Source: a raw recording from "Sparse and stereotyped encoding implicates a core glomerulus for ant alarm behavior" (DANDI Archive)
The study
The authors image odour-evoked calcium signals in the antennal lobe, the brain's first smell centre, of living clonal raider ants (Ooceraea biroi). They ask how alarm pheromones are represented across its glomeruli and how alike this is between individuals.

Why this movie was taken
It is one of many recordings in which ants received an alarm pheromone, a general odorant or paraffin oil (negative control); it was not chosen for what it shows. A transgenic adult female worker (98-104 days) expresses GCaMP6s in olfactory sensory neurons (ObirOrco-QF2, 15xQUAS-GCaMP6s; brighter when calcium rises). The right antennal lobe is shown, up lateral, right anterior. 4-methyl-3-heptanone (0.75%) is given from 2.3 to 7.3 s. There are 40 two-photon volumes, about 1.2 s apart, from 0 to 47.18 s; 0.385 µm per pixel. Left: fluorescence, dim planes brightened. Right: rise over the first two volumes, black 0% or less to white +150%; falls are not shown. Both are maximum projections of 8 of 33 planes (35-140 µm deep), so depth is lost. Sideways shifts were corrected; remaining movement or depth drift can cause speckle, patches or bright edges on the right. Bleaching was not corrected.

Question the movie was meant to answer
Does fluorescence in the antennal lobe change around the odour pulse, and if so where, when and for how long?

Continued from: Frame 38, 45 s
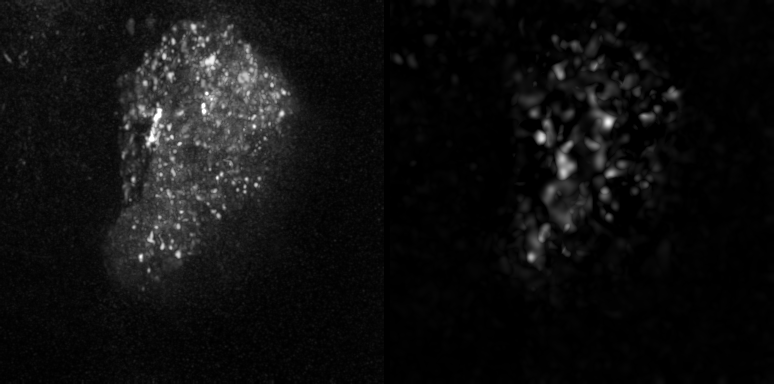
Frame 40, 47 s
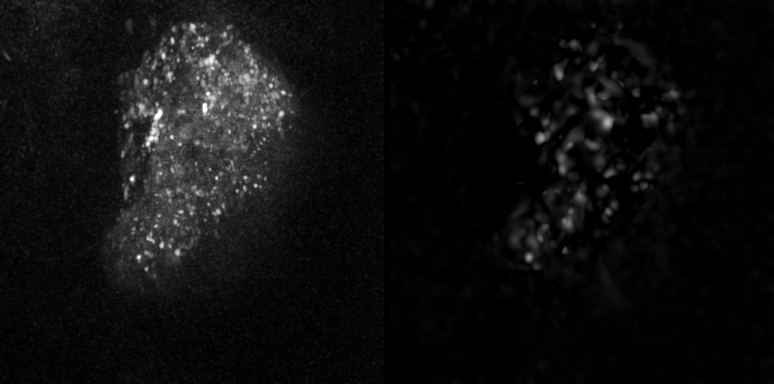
The lobe ends the recording still shifting, about 40 s after the pheromone ended, with no sensory terminals showing a convincing odour-locked response. At 46 s the lateral spot, three-lobed posterior patch and a compact lateral patch strengthen together, much as at 44 s, while the posterior-margin spot dims. One volume later the posterior patch shrinks to a remnant, the lateral patch loses most of its rise and the margin spot dims further. Joint firing and clearance could be that fast, but a faint streak appears beyond the anteromedial margin as they fade, and movement explains the shared timing better.

The rounded medial area breaks up at 46 s and becomes speckled fragments, supporting a glomerulus moving through view rather than firing. The compact spot beside the lateral spot ends near a quarter of its peak, after about 10 s of gradual decline, so it remains the best case for spontaneous calcium.

Fluorescence therefore changes throughout, but irregularly and mostly after the pulse, and the lobe as a whole ends about 15% dimmer, from bleaching or drift. In related work on this species, alarm pheromones at 3-48% activated only a few of about 500 glomeruli [PMC11265976]. At the 0.75% used here, a weak responder hidden by movement or outside the displayed planes could be missed.

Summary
Olfactory sensory neurons carry odour information from the antenna to the antennal lobe. There, in insects generally, axons sharing a receptor converge on a glomerulus, and GCaMP6s reports calcium in their terminals. At 0 s the resting lobe shows punctate axonal neuropil; little rise is seen because these volumes are the baseline. The tissue is already moving before the pheromone and keeps moving through the pulse. A posterior spot holds from 2 to 6 s but falls as a fibre outside the lobe slips back at 7 s. A compact patch appears at 6 s, is gone by 10 s and returns stronger without odour.

From 8 s patches become widespread, strongest at 21 s, then rearrange repeatedly, with abrupt changes at 22, 31, 44 and 47 s. The lateral spot and three-lobed posterior patch strengthen as the lobe moves away from its starting position, so displacement, partly in depth, probably dominates them. One compact spot behaves differently: it brightens abruptly at 36 s, then fades smoothly to 47 s while its surroundings stay level. Local spontaneous calcium is likely there, but unproven.

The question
Partly. Measured fluorescence does change: weak, unstable patches appear from 2.4 s, and widespread lateral, central, posterior and medial rises from about 8 s, irregularly to 47 s. However, the frames from 2 to 8 s show no convincing glomerular response to the pulse. The strongest rises come later, including 21, 29-30, 39 and 44 s. Tissue outside the lobe shifts, appears or vanishes at 7, 10, 23, 35 and 42 s, which indicates movement. In another recording of the same ant with the same odour and dose, a compact patch climbs through the pulse to well over 100% at 8.5 s; nothing here does so. I therefore cannot give a reliable location or duration for odour-evoked calcium. The movie does not show that none occurred, since weak responses, decreases and glomeruli outside the displayed planes could be missed.

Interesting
1. The fibre outside the lobe moves near pulse onset, and the anterior ring of puncta has not returned by 47 s. This need not be a reaction to odour: the lobe changed as much in the volume before, and two other alarm-pheromone recordings of this ant show no such step at onset. The displacement is fairly certain; its cause is a guess. Filming the legs, mouthparts and abdomen during pheromone, paraffin oil and air-only trials would test this.

2. The compact spot, about 4 µm wide, rises within about two volumes and declines over about 10 s, independently of the lobe's movement. Spontaneously active terminals are the best explanation, with moderate confidence, because a small structure drifting through the planes could look similar. The lateral spot also stands out in the fluorescence but follows displacement closely. A calcium-insensitive red reporter in the same neurons, full-depth registration and no-odour recordings could separate calcium from displacement.

3. The ring at 0 s and the rimmed medial area at 45 s could be glomeruli with sensory axons concentrated in their outer layer, as in honeybees. Confidence is low to moderate, because projection and movement can also create rims. The ring dims by about 45%, against about 15% for the whole lobe, so drift in depth or falling calcium may add to bleaching. Single-plane imaging, followed by synapsin staining of the same lobe, would test this.

